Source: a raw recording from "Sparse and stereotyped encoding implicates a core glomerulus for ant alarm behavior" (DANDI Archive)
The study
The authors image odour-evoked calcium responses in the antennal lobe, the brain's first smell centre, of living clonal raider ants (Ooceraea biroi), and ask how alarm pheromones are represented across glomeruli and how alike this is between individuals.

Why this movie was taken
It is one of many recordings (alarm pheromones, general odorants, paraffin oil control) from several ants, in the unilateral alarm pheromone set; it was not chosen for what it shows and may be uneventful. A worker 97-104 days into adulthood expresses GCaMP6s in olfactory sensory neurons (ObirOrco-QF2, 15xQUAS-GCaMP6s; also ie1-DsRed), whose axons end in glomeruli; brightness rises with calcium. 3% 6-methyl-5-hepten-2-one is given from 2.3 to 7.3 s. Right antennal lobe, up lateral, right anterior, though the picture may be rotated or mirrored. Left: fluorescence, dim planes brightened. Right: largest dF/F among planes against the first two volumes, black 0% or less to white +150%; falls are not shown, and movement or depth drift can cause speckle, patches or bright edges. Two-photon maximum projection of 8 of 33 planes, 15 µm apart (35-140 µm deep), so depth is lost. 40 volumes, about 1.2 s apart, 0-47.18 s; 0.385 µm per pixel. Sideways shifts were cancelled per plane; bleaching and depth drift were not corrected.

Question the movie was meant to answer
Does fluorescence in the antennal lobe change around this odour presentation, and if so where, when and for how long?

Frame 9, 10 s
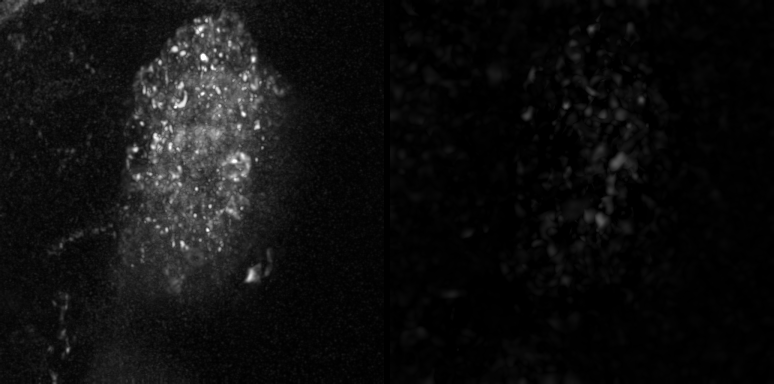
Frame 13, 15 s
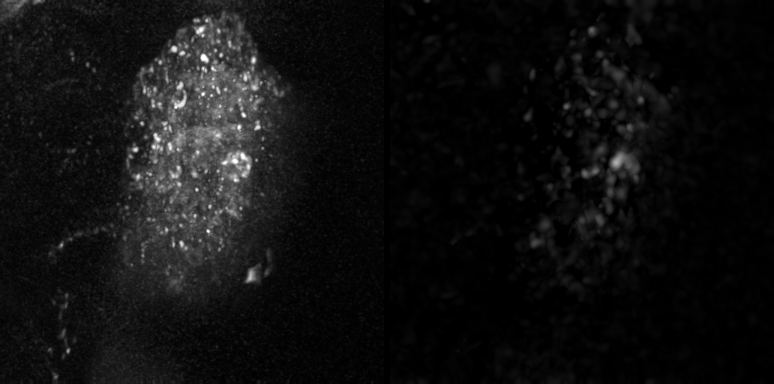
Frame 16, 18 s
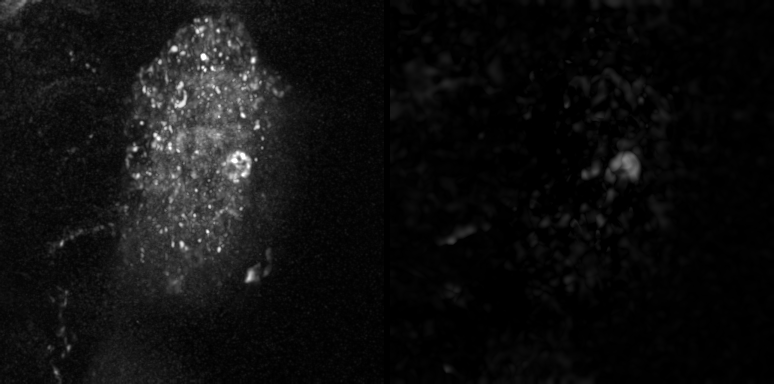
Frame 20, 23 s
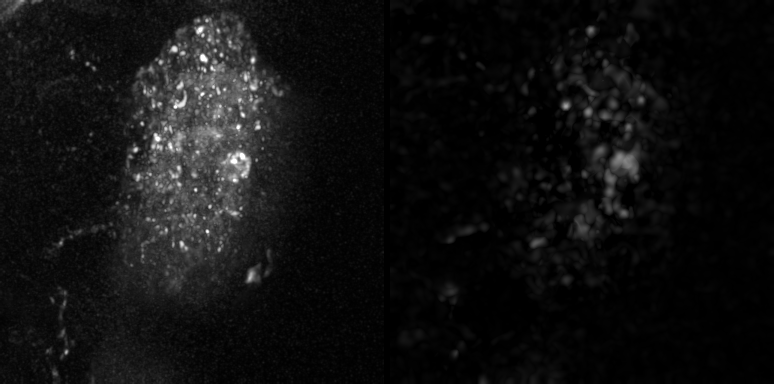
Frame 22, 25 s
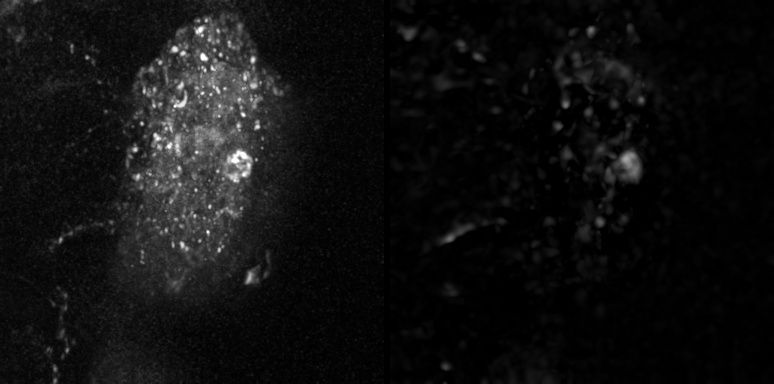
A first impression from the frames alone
One glomerulus brightens late and stays raised for over 30 s after a 5 s ketone pulse. Seen: the glomerulus is dimmer than baseline during most of the pulse and exceeds it from about 10 s. It is the main isolated dF/F signal at 12-13 s and again at 18-22 s, is highest around 18-25 s, and declines to a small excess by 47 s. At 12-13 s and 18 s most of the lobe is near baseline, so a return to the starting depth does not easily explain the excess. Known: GCaMP6s clears calcium within seconds, so a plateau this long needs continued input, lingering odour or slow calcium handling. Inference: a slow, off-weighted or tonic sensory response to an alarm pheromone, with focus modulating its size and shape. It would matter if one channel kept the alarm signal after the odour had gone.

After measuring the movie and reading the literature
One ketone-responsive smell glomerulus stays bright after the puff
In the ant's first smell centre, one small ring-shaped unit brightens about 6 s after an alarm-related ketone puff begins and is still raised 40 s later; this long tail is seen in 3 of 4 ketone recordings (2 of 3 ants), but its cause, and the no-odour control, are untested.

Controls first: no paraffin oil trial, odour-clearance measurement or full 33-plane alignment was available, so vehicle, lingering odour and depth remain partly open.

After a 5 s puff of 6-methyl-5-hepten-2-one, one rimmed glomerulus about 10 µm across, halfway along the lobe's edge, brightens alone. It passes its starting level at about 8.5-10 s, reaches about +50% at 18-25 s and is +20% at 47 s, while the rest of the lobe stays flat or fades. None of 587 discs elsewhere exceeds +14% at the plateau, though one reaches +27% at the end.

Could focus do this? Planes are 15 µm apart and the picture is a projection, so it could in part. Comparing only frames whose surrounding tissue looks alike, the glomerulus is still up by 67% at 17-28 s and 52% at 36-44 s relative to the pulse, first of 327 places.

Repetition is good for the rise and incomplete for the tail. The late rise ranks first in 4 of 4 ketone movies, three ants; the tail past 36 s is present in 3 of 4, two ants. In the third ant the rise is small, begins only at 19 s and is gone. Unaided searches find the ring in all four with one baseline and window, but with other choices drift-like or other slow spots win. With 4-methyl-3-hexanol the same ant lights other glomeruli, and this one falls, in a movie that drifts. Matching between ants is by eye.

Two parts of the first reading need correction. The dip begins with a whole-lobe jump at odour onset, so it is not evidence of inhibition. The late start is not evidence of an off response: alcohol responses begin at about 7.3 s, and the laboratory's follow-up uses frames 1-5 as baseline because responses typically come later.

What is left is persistence. Alcohol responses halve by 17-19 s; the ketone response takes the whole recording. Seen: the tail. Untested: whether ketone lingers, the receptor releases slowly, or the neurons keep firing. Lingering ketone is slightly preferred (inference).

The source paper could not be read. Its title suggests stereotyped odour-specific glomeruli, so the responding glomerulus itself is probably expected. The nearest opened paper, PMC11265976, reports slower decline in another glomerulus for another ketone with age; fly sensory axons give prolonged responses too. This is a probably real, mostly repeatable response and a new case of a known kind.

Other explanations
1) Depth drift (about 10% as whole cause, 25% as major part of the tail). For: planes are 15 µm apart and the glomerulus about 10 µm wide; lobe pattern falls to r 0.72 with baseline by 47 s; 2-5 lobe-pattern components fit 77-91% of the ROI trace, a permissive fit; in the alcohol movie the ring falls about 35% with drift; slow risers at other places: +53% at (240,152) in rec_16000746, +56% at (135,170) in rec_16004904, +60% at (105,173) in rec_16003485, which may be drift or activity; in rec_16000746 the right panel at the ring is already 25% during the pulse and the ring jumps again with a depth jump at frames 38-40. Against: depth-matched pairs leave it rank 1 here and in rec_16003485. 2) Slow ketone clearance (about 45% as main cause of the tail): untested. 3) Slow receptor or intrinsic calcium handling (about 30%): untested; GCaMP6s decay alone is too fast (established knowledge). 4) True off response: about 5%, the alcohol is comparably delayed. 5) Spontaneous event: about 5%; repeats in 4 of 4, but rec_16004904's timing (19 s) would fit it. 6) Air, valve or vehicle: about 7%; only the one alcohol trial argues against it.

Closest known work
Nearest: PMC11265976, passages and Methods opened. Same: species, line, rig, stereotyped alarm-responsive glomeruli with time series, and one glomerulus (PGb) that declines more slowly for 3-hexanone in old than young ants. Differs: odour, 48% concentration, age comparison. Left as possibly new: the specific ketone tail past 36 s (3 of 4 movies), unless the unread source paper plots it. PMC5960692, passages opened: Drosophila sensory axons with on, off and prolonged responses, odour pulses checked by photoionisation detector; differs in species and odours. PMC3499765, opened, search terms not matched: receptor-dependent dynamics by its abstract. PMC9941220, opened, no match for this ketone. PMC3325939, abstract only: tonic lobster receptor neurons.

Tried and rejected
Off response: unnecessary, the alcohol starts at 7.3 s. Inhibition during the pulse: unproven, the dip starts with a lobe-wide jump; the ring in rec_16003485 shows no dip (+8 to +14%), those in rec_16000746 and rec_16004904 do (about -5 to -13%), so a small genuine dip is not excluded. Whole-lobe brightening: lobe median falls. Display clipping: would cap, not create, the rise. Projection, per-movie contrast and maximum dF/F: the right panel cannot show falls and can turn drift into rises, so the left panel was used; the left panel is also a maximum over 8 of 33 planes with dim planes brightened, so percentages are not true dF/F, and skipped planes could create or hide change. All 40 volumes are present, so excerpting in time is not the cause. Lobe-pattern regression: too permissive. My earlier statement that the blind search chose the ring in all four holds only for one baseline and window. Searches for ketone tails in ants found none.

